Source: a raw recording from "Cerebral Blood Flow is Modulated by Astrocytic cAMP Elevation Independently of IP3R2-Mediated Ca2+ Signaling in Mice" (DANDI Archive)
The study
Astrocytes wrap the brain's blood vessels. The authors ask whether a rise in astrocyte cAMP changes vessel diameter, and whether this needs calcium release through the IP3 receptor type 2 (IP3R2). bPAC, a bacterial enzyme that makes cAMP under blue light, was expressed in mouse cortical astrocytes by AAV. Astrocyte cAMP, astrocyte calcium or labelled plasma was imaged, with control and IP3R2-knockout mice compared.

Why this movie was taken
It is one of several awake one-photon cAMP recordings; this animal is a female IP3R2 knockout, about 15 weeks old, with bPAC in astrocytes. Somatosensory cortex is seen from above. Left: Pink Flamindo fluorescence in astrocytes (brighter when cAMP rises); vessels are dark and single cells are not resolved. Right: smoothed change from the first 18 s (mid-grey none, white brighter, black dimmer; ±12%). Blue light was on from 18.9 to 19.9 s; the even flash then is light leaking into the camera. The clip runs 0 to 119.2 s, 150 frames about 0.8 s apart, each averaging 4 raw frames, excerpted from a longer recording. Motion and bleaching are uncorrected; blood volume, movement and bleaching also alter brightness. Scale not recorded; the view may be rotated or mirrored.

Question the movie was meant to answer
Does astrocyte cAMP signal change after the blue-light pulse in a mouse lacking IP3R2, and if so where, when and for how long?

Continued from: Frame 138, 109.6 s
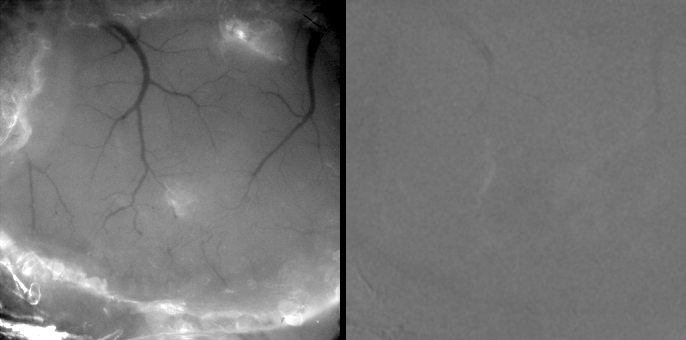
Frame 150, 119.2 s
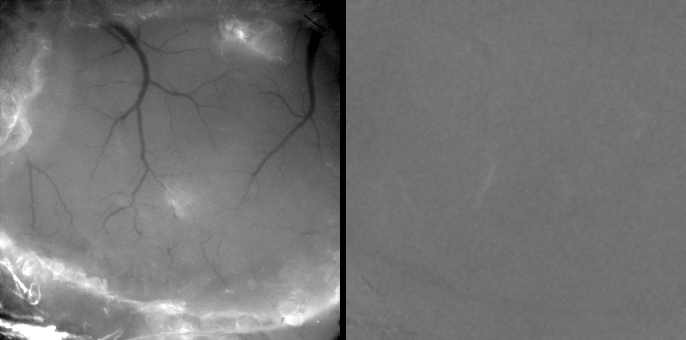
Astrocyte cAMP has probably settled at rest, about 100 seconds after the light in this mouse without IP3R2. The last Pink Flamindo contrast between the lower patch and the second tree no longer stands out from the background. Tissue and margins now lie together about 1.3% below baseline; that common end value fits general bleaching better than cAMP under its resting level.

Blood content still flickers: the upper central trunk and second tree darken at 111.2 s, the lower central branch and small side vessels lighten at 112.8 s, and by 119.2 s mainly that lower branch remains lighter. Its dark profile is about 8% narrower than before the pulse and has not moved, so slight local narrowing is likelier than a lasting shift of the brain. The larger trunks keep their width within about 2%, so this is not a response of the whole tree.

Overall, the movie favours a broad cAMP rise within about a second of the pulse, held for some 12 s and then fading, with most of it gone about 50 s after the light on the far side of the central tree and about 80 s after it between the patch and the second tree, so IP3R2 seems unnecessary for it. Without a bPAC-free control here, a light-induced sensor or blood contribution cannot be fully excluded.

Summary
Astrocytes cover the cortex and wrap its vessels. Here they carry bPAC, which turns ATP into cAMP under blue light without needing receptors or IP3R2; phosphodiesterases then remove it. Before the pulse, Pink Flamindo showed resting cAMP with no lasting rise, while blood content already fluctuated in the vessels (3.2 to 18.4 s). The 19.2 s flash was mostly light leak, and some leak remained at 20.0 s. With the light off at 20.8 s, tissue was 6 to 10.5% brighter across most of the exposed cortex, strongest around the patch below the central vessel tree. This level held, with swings but no net growth around the patch, to about 32 s, then faded slowly. At 61.6 s more than half of the gain remained around the patch, at 81.6 s about a quarter to a third, and by 119.2 s tissue and margins lay together about 1.3% below baseline. The likeliest account is bPAC making cAMP for some seconds, followed by slower clearance. Blood-volume swings, slight movement or shared light changes shaped the faster steps, and bleaching probably deepened the late fall. No sustained whole-tree dilation or constriction was established: the widths of the larger trunks changed by only about 2%, with mixed signs.

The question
Largely answered. Yes, the astrocyte cAMP signal changes after the pulse in this IP3R2-knockout mouse. It is raised at 20.8 s, after the light has ended, across most of the exposed cortex and most strongly around the lower patch. It holds to about 32 s, halves about 30 s after the light on the far side of the central tree and 45 to 50 s after it around the patch and toward the second tree, and is nearly gone after about 50 and 75 to 80 s respectively. Onset is hidden by the flash, saturation clips the brightest moments, and blood and bleaching blur the end. Without a bPAC-free control, a light-induced sensor change cannot be excluded. It is less likely, because blue light alone did little to Pink Flamindo in HeLa cells (PMC5544736) and photoactivation of the related sensor R-GECO1 halves within about a second (PMC3586699). A wild-type recording in the dataset shows a rise of similar size and duration, but single recordings cannot show whether IP3R2 alters either.

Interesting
1. The signal fades unevenly. Tissue on the far side of the central tree loses half its gain in about 30 s, tissue between the patch and the second tree in about 50 s, although the upper cortex on both sides started with similar gains. The half-time follows the brightness of the blue flash (correlation about 0.85) while the size of the rise does not, and a second recording of this mouse repeats this. A larger light dose may therefore keep bPAC active longer, but two other animals did not show the relation, so local expression or phosphodiesterase activity remains possible. Low to moderate confidence. Test: vary and reposition the light, map bPAC expression, and block phosphodiesterases.

2. Surface vessels often change one frame before tissue brightness does, at 24.0 to 24.8 s, 67.2 to 68.0 s and 86.4 to 87.2 s, and after 56 s the two correlate best with that 0.8 s lead. Blood may reach or leave surface vessels before capillaries. Low confidence: the window margin follows in the same way, and the lead is not consistent in other recordings. Test: faster imaging with haemoglobin reflectance, labelled plasma and pupil tracking.

3. The lower central branch grows lighter from about 64 to 74 s, most steadily after 95 s, and its profile ends about 8% narrower without moving. This could be late local narrowing, but the same branch was faintly light at 0.0 s and did not narrow in another recording of this mouse, favouring spontaneous tone. Low confidence. Test: two-photon diameter measurements, with and without bPAC.

